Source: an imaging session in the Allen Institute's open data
# A motor cortex neuron that switches on as the mouse stops drinking

For ten minutes, one neuron in a mouse's motor cortex controlled a water spout. When the neuron was active the spout moved closer, and when it arrived the mouse could drink. One might expect such a cell to wait for the start cue and then fire. This one kept a different schedule. It fell silent while the mouse drank, and it switched back on at the moment the licking rhythm faltered, when its activity could earn nothing. That burst lasted into the next trial and may have given the spout a head start.

The session suggests how a neuron's place in an ordinary behaviour, drinking, could shape its apparent skill at an artificial one. It is a small record: one neuron followed for 57 trials, and 19 cells or parts of cells followed for less than a minute, all in one mouse.

## The circuit and the task

The cells lay 125 micrometres deep in primary motor cortex, at the top of layer 2/3, in a five-month-old female mouse held by the head under a two-photon microscope. Their signals presumably came from the red calcium indicator jRGECO1a, which brightens when a neuron fires. In mice of this kind it mainly labels pyramidal neurons (PLoS One, 2018, PMC6181368), so these were probably excitatory cells. The mouse was also bred for genetic access to noradrenaline neurons, but nothing here is taken as a measure of that system.

Each trial began with the spout pulling back out of reach and a sound cue. Whenever the chosen neuron's brightness exceeded a fixed threshold, the spout stepped forward, faster for brighter signals. About nine steps, or 6 mm, within ten seconds brought it to the position where a lick released water. The mouse then had 2.2 seconds to drink, after which the neuron had to stay quiet for half a second before the next trial could be set up. The next cue usually came about four seconds after the water.

Other work with this task found that mice raise the chosen neuron's activity within tens of trials, while most nearby neurons change little (Daie and colleagues, bioRxiv preprint, 2026, PMC12991118). How much practice this mouse had is not recorded.

The session had two runs. The first lasted 56 seconds and followed 19 sites, one of them the cell in control. The main run began about 19 minutes later and recorded only its controlling neuron, which brought in the spout on 36 of 57 trials, in a median of 4.5 seconds. Activity below is given as a percentage above the cell's resting brightness at that point in the run.

## Drinking silences the neuron

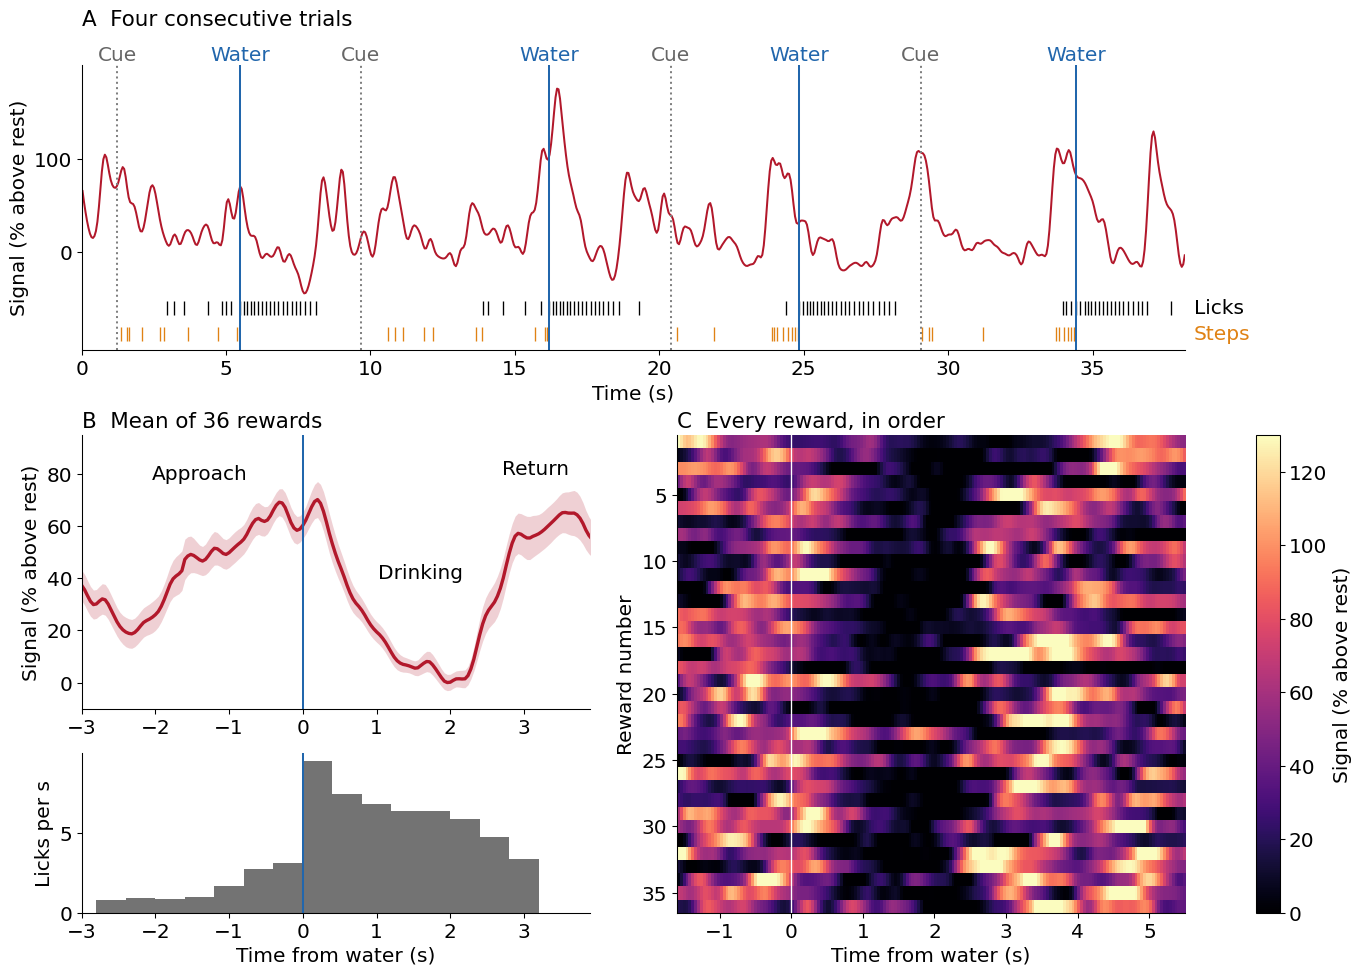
*The controlling neuron in the main run. It is active as the spout approaches, quiet during drinking, and active again before the next cue. Shading shows the standard error.*

In the last second before water, the neuron stood 60% above rest. That much is guaranteed by the task, since only its activity could bring the spout in. It then fell quiet well before the task required it to. Its signal halved within about 0.7 seconds of the water, and between 1.2 and 2.2 seconds it was only 5% above rest. It fell on 35 of the 36 rewards.

This was more than a burst fading back to its usual level. The neuron averaged 31% above rest over the whole run, and none of a thousand time-shifted comparisons gave less than 17%. During drinking it exceeded the spout's threshold only 3% of the time, against 36% in the second before water.

Tongue movement alone does not appear to silence it. During rhythmic licking at the still dry spout, the neuron averaged 47% above rest. That comparison is biased, because the spout was within reach only after the neuron had been active. It does show that the cell could be active while the tongue was working.

The likely explanation is that steady drinking is a distinct motor state in which this cell loses its drive. It might be inhibited by local interneurons, or the input that accompanies some other movement might stop while the mouse holds still to drink. Calcium signals cannot distinguish these.

## It returns as the licking rhythm breaks

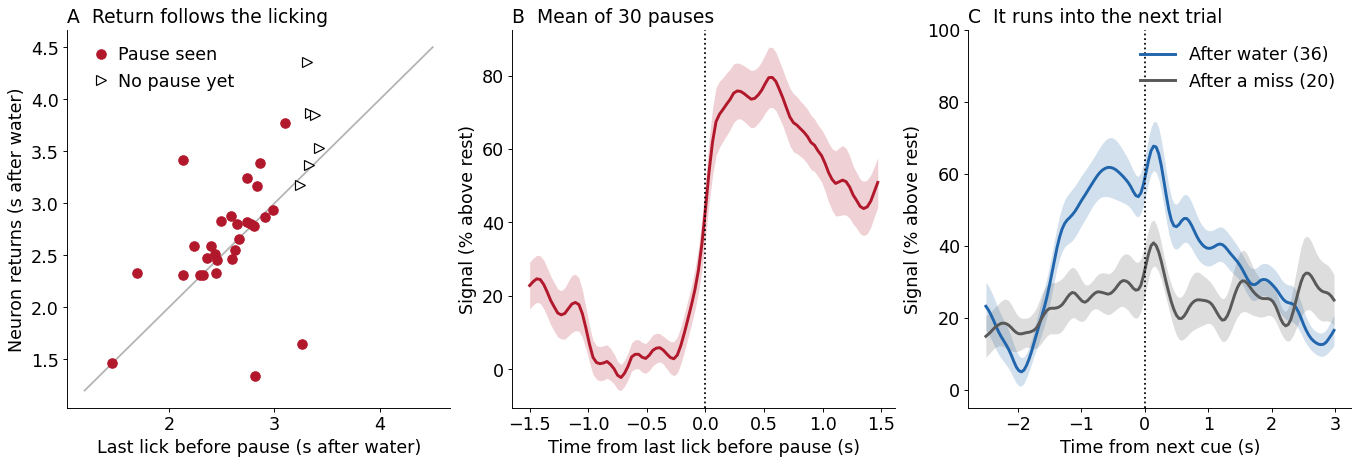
*A: the neuron's return against the last lick before a pause; the grey line marks equal times. Triangles are bouts still unbroken when lick recording stopped. B: activity around the pause. C: activity around the next cue.*

The licking rhythm ran down steadily after each reward, from 8.4 licks per second just after the water to 5.4 near the end of the bout. The neuron did not creep up as it slowed. It stayed quiet and then came back abruptly, at a median of 2.8 seconds after the water. Between 2.7 and 3.7 seconds it averaged 58% above rest, as much as when it was winning the reward.

The return was tied to the first pause in licking, meaning a gap longer than 0.22 seconds after the first second of drinking. Such a pause was seen after 30 rewards. Across it, the neuron jumped from 6% to 75% above rest, and it rose in all 30 cases. Most of the climb took about a quarter of a second. It was half complete at the last lick before the pause, roughly 0.2 seconds before the next lick was due. On average, the neuron therefore became active before the missing lick.

A fixed delay after water explains this poorly. When pause times were swapped between rewards, the jump was only about half as large (38 percentage points against 70). Later pauses went with later returns, with a rank correlation of 0.45. In the six bouts that ran unbroken until lick recording stopped, the neuron stayed quiet until at least 3.2 seconds. The link was not perfect: on two rewards the neuron became active more than a second before the pause. Nor did the pause always end the bout, since another lick followed within a second in 21 of the 30 cases.

Movement of the brain is an unlikely source of the jump. Its position, measured about once a second, differed by less than half a micrometre on average before and after the pause. Over the run, quick shifts in position accounted for about 5% of the variation in the signal. The image was, however, less steady when the neuron was active (correlation −0.42), especially during the approach, which hints that its bursts accompany body movement. Allowing for both left most of the jump intact.

Signals of this kind are known elsewhere. In the same task, motor cortex populations change their activity when reward consumption ends (Daie and colleagues). Cerebellar Purkinje cells ramp before licking bouts start and stop (eLife, 2022, PMC9075950). My guess is that this neuron belongs to whatever action replaces drinking, perhaps a shift of the jaw, forelimb or posture. It could instead help to end the bout. Leading the missed lick does not show that it caused the miss.

## The burst carries into the next trial

The returning burst came when the spout was already in, so it earned nothing directly. It could even cost time: after 9 of the 36 rewards, activity broke the required quiet period and delayed the next trial, by up to 2.8 seconds.

More often it fell just after that check and was still under way at the next cue. In the second before a trial began, the neuron stood 57% above rest if the previous trial had been rewarded, and 27% if it had been missed. This difference held after allowing for time in the session.

The spout then took 2.9 steps in the first second after the cue, against about one step after a miss. Part of that gap arose because misses clustered late in the run, when the spout moved less anyway. With that allowed for, the advantage was one to one and a half steps and statistically borderline. In the first 37 trials it was 3.1 steps against 2.2, with only six misses to compare. On successful trials, 35% of all steps came in that first second.

The cue itself added little. As the spout withdrew and the cue sounded, the signal dipped and then rose briefly to about 15 percentage points above its earlier level, after both rewards and misses. Much of what looks like a prompt response to the cue was activity that had begun before it.

This could make success feed on itself, since a reward leads to drinking, the end of drinking to a burst, and the burst to early steps. Success did follow 78% of successes and only 35% of misses, but with time in the session allowed for the effect was uncertain (p = 0.07). The carry-over of activity is well supported here, the head start less so, and an effect on the final outcome is not established.

Daie and colleagues found that higher population activity before a trial predicts a shorter trial, and they interpret it as preparation. In this neuron, much of the activity before a trial was timed by the end of the previous drink, and it did not reliably predict a shorter trial (rank correlation −0.18).

## The neuron showed no clear learning

The neuron succeeded on 8 of its first 10 trials, which left little room to improve. Over the first 37 trials, its activity during the response period showed no trend (rank correlation −0.05), and trials did not shorten. Across the run it was no more active while it controlled the spout, at 29% above rest, than between trials, at 35%.

One change could be mistaken for learning. The burst after drinking averaged 16% on the first four rewards and 64% on the rest. Yet on the first three rewards the mouse, once drinking, licked without a pause for as long as licks were recorded, and the neuron returned late, at 3.8 to 4.4 seconds. The change may therefore lie in how long the mouse drank.

The neuron also seems to predict licking. Of 61 licking bouts that began during trials, 87% started within a second of a step, with a median delay of 0.17 seconds. But the apparatus supplies that order. Licks registered only when the tongue touched the spout, which never happened before the fifth step, so the mouse may already have been licking the air. The other eight bouts mostly began with the neuron at rest, so licking did not seem to need its activity.

There was also no clear evidence that the spout's steps excited the neuron in return. Its signal dipped and rebounded after a step, but overall it was no greater than after threshold crossings between trials, which moved nothing. The simplest reading is that an existing pattern of activity was good enough for the task.

## Success collapsed while the bursts continued

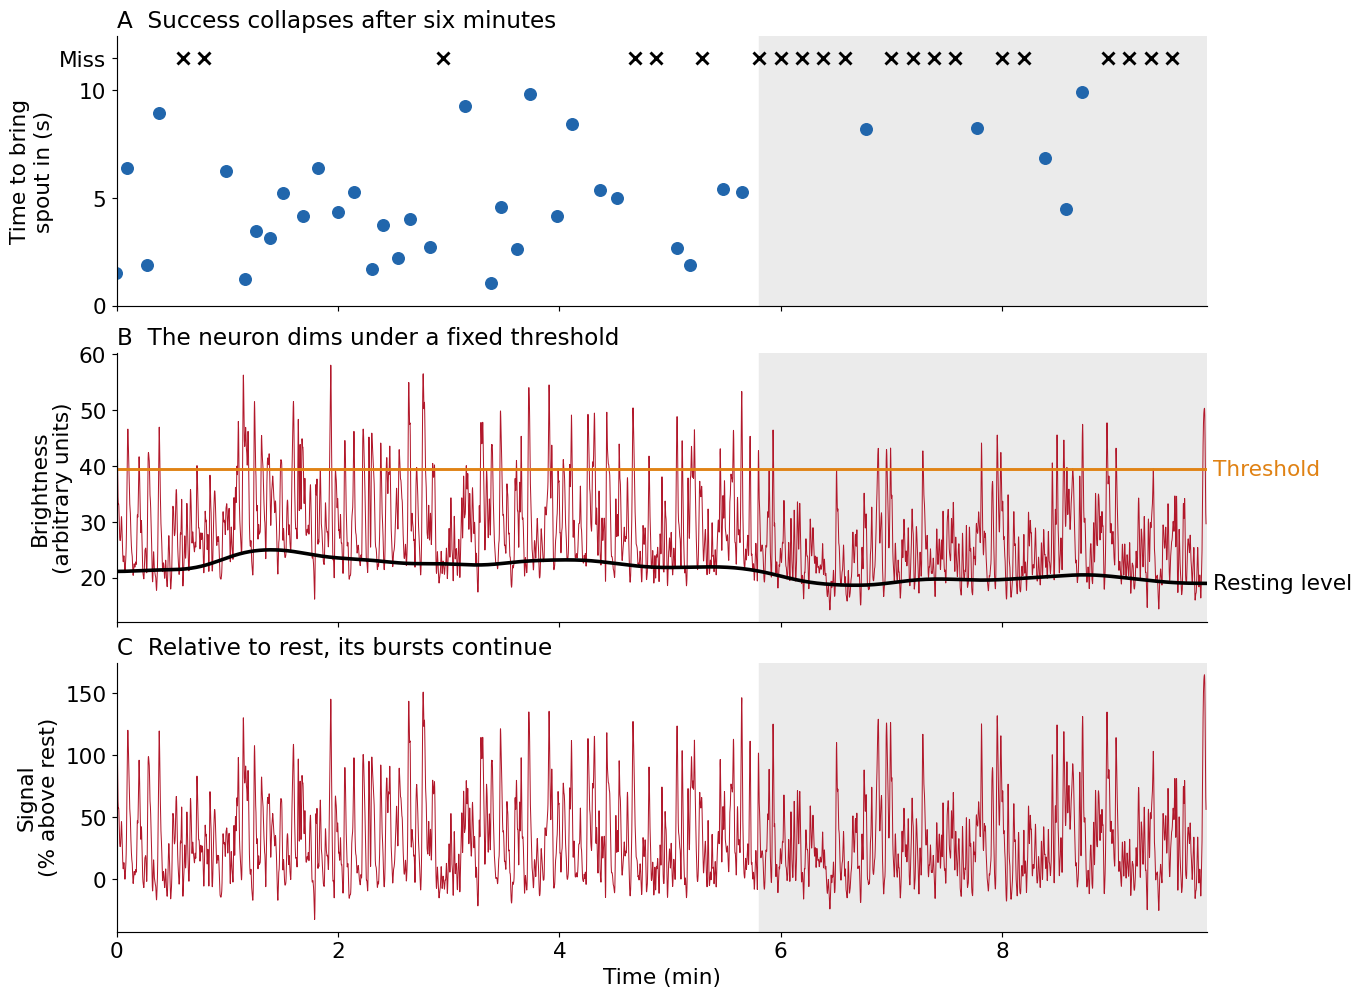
*The main run. The grey area covers the last 20 trials. The spout obeyed absolute brightness (B), so dimming mattered even though bursts relative to rest (C) changed little.*

The neuron won 31 of the first 37 trials and only 5 of the last 20. A late decline like this suggests a sated or tired mouse. Yet the mouse collected every reward offered, with the same median delay of 0.11 seconds early and late.

The neuron also kept bursting. It produced 16.0 large bursts per minute in the first period and 15.6 in the second, with average peaks of 109% and 104% above rest. What changed most was its absolute brightness. The resting level fell by 13%, and the brightest moments fell by about the same proportion. Because the threshold stayed fixed, the share of trial time spent above it dropped from 17% to 7%.

Restoring the earlier brightness would have raised that share to 13%. By a rough estimate from how brightness drove the spout, it would have rescued about 10 of the 15 late misses. The estimate falls to 4 or 5 if the loss was a constant amount of background light instead of a proportional dimming.

Most of the dimming came near the six-minute mark, around the time the image drifted sideways by about one micrometre, which fits drift better than steady bleaching of the indicator. A biological contribution remains possible. Activity during trials slipped from 31% to 27% above rest, the few late bursts after drinking were as bright as early ones, and fewer rewards meant fewer such bursts. The mouse also touched the spout less often, though it was less often within reach. Still, much of the failure probably arose between the neuron and the machine.

## Neighbouring neurons divide up the approach and the drink

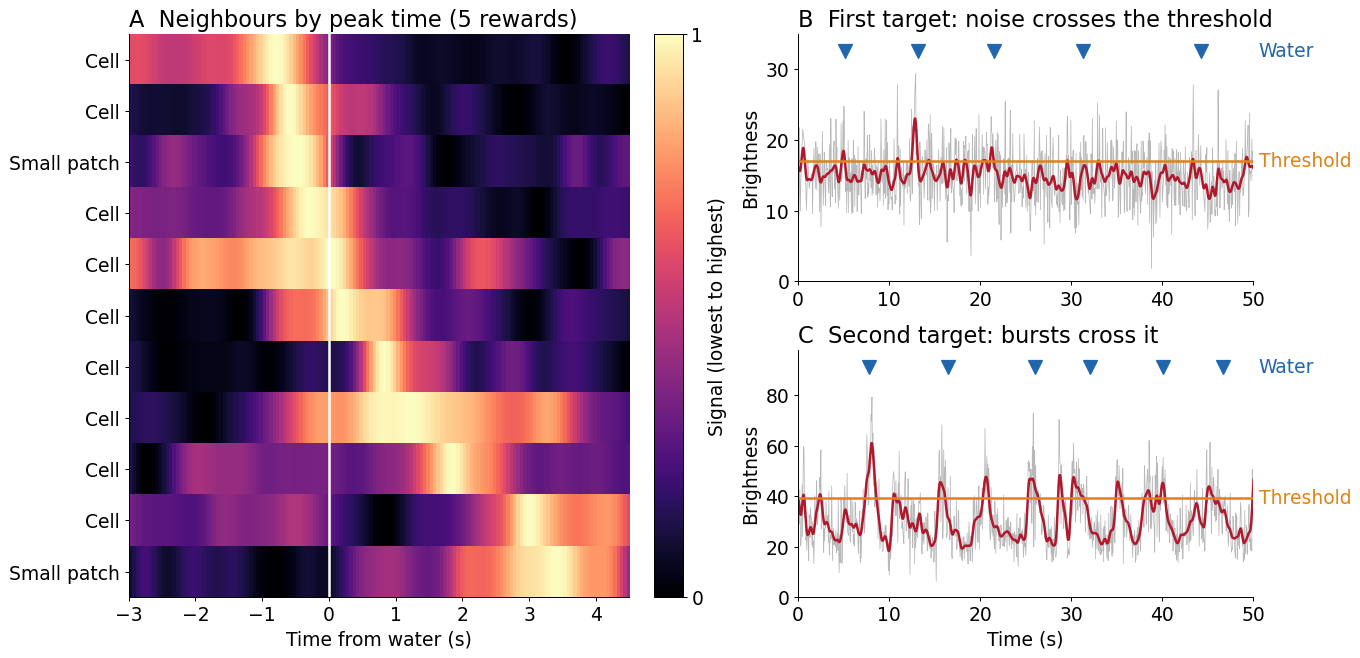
*A: the nine clearly active cells and two smaller patches of the short first run, each scaled to its own range. B and C: the controlling cell of each run, with single frames in grey and the smoothed signal in red.*

The short first run gives a glimpse of the surrounding circuit over five rewards. Eleven of its 19 sites showed clear calcium signals, and they peaked at different times. Nine were the size of cell bodies. Two were only about 3 micrometres across and may be dendrites or fragments of cells.

Five cells and one small patch peaked around the spout's arrival, from 0.8 seconds before the water to 0.15 seconds after. One cell peaked 0.8 seconds after the water, responding on three of the five rewards. One stayed on through drinking on four of the five and followed the lick rate (correlation 0.57), the opposite of the main run's neuron. Another peaked at 1.8 seconds, mostly through a single large event. The last cell peaked at 2.9 seconds and the other patch at 3.4, as licking wound down. That last cell could be the one later given control, but identities cannot be matched between runs.

The broad order was repeatable, although the six early peaks often changed places. The order on any four rewards predicted the order on the fifth with a mean rank correlation of 0.70, against 0.04 for time-shifted activity. The sites were otherwise only loosely coupled, with a median correlation of 0.10 between pairs among all 19.

The other eight showed little beyond noise. Five of them were slightly brighter during the approach than during drinking, which may reflect light from surrounding axons and dendrites. Three showed no reliable difference. A minute is too short to call any of them unresponsive.

The sequence probably reflects successive actions, each with its own inputs: reaching for the spout, drinking, and stopping. It need not mean that one cell excites the next. On this view, the main run's neuron is among those that take over as drinking ends.

## A nearly silent cell also earned water

The cell in control during the first run was one of the eight quiet ones. Less than a tenth of its variation persisted from frame to frame as a calcium signal does, against 53% for the main run's neuron. Even so, it won all five completed trials, each in 3.7 to 6.0 seconds.

Its threshold lay inside the measurement noise, and 27% of frames exceeded it. Fast flicker alone would have supplied 86% of its signal above threshold, compared with about 30% for the main run's neuron. Its commands to the spout carried on through drinking at nearly their usual rate.

Apart from one clear burst before the second reward, these rewards thus owed little to the cell's firing, and the neighbours ran through their sequence regardless. That favours the view that the sequence belongs to getting and drinking water, and does not depend on successful control of a neuron.

## What remains open

The firmest result is that one superficial motor cortex neuron was quiet during steady drinking and switched on sharply as the rhythm broke. No record of body movements or arousal was available, so the action behind that switch is unknown. Light from surrounding tissue could also contribute to the signal. Varying the amount of water would test the account: a longer drink should delay the burst, and a longer wait between trials should remove any head start.

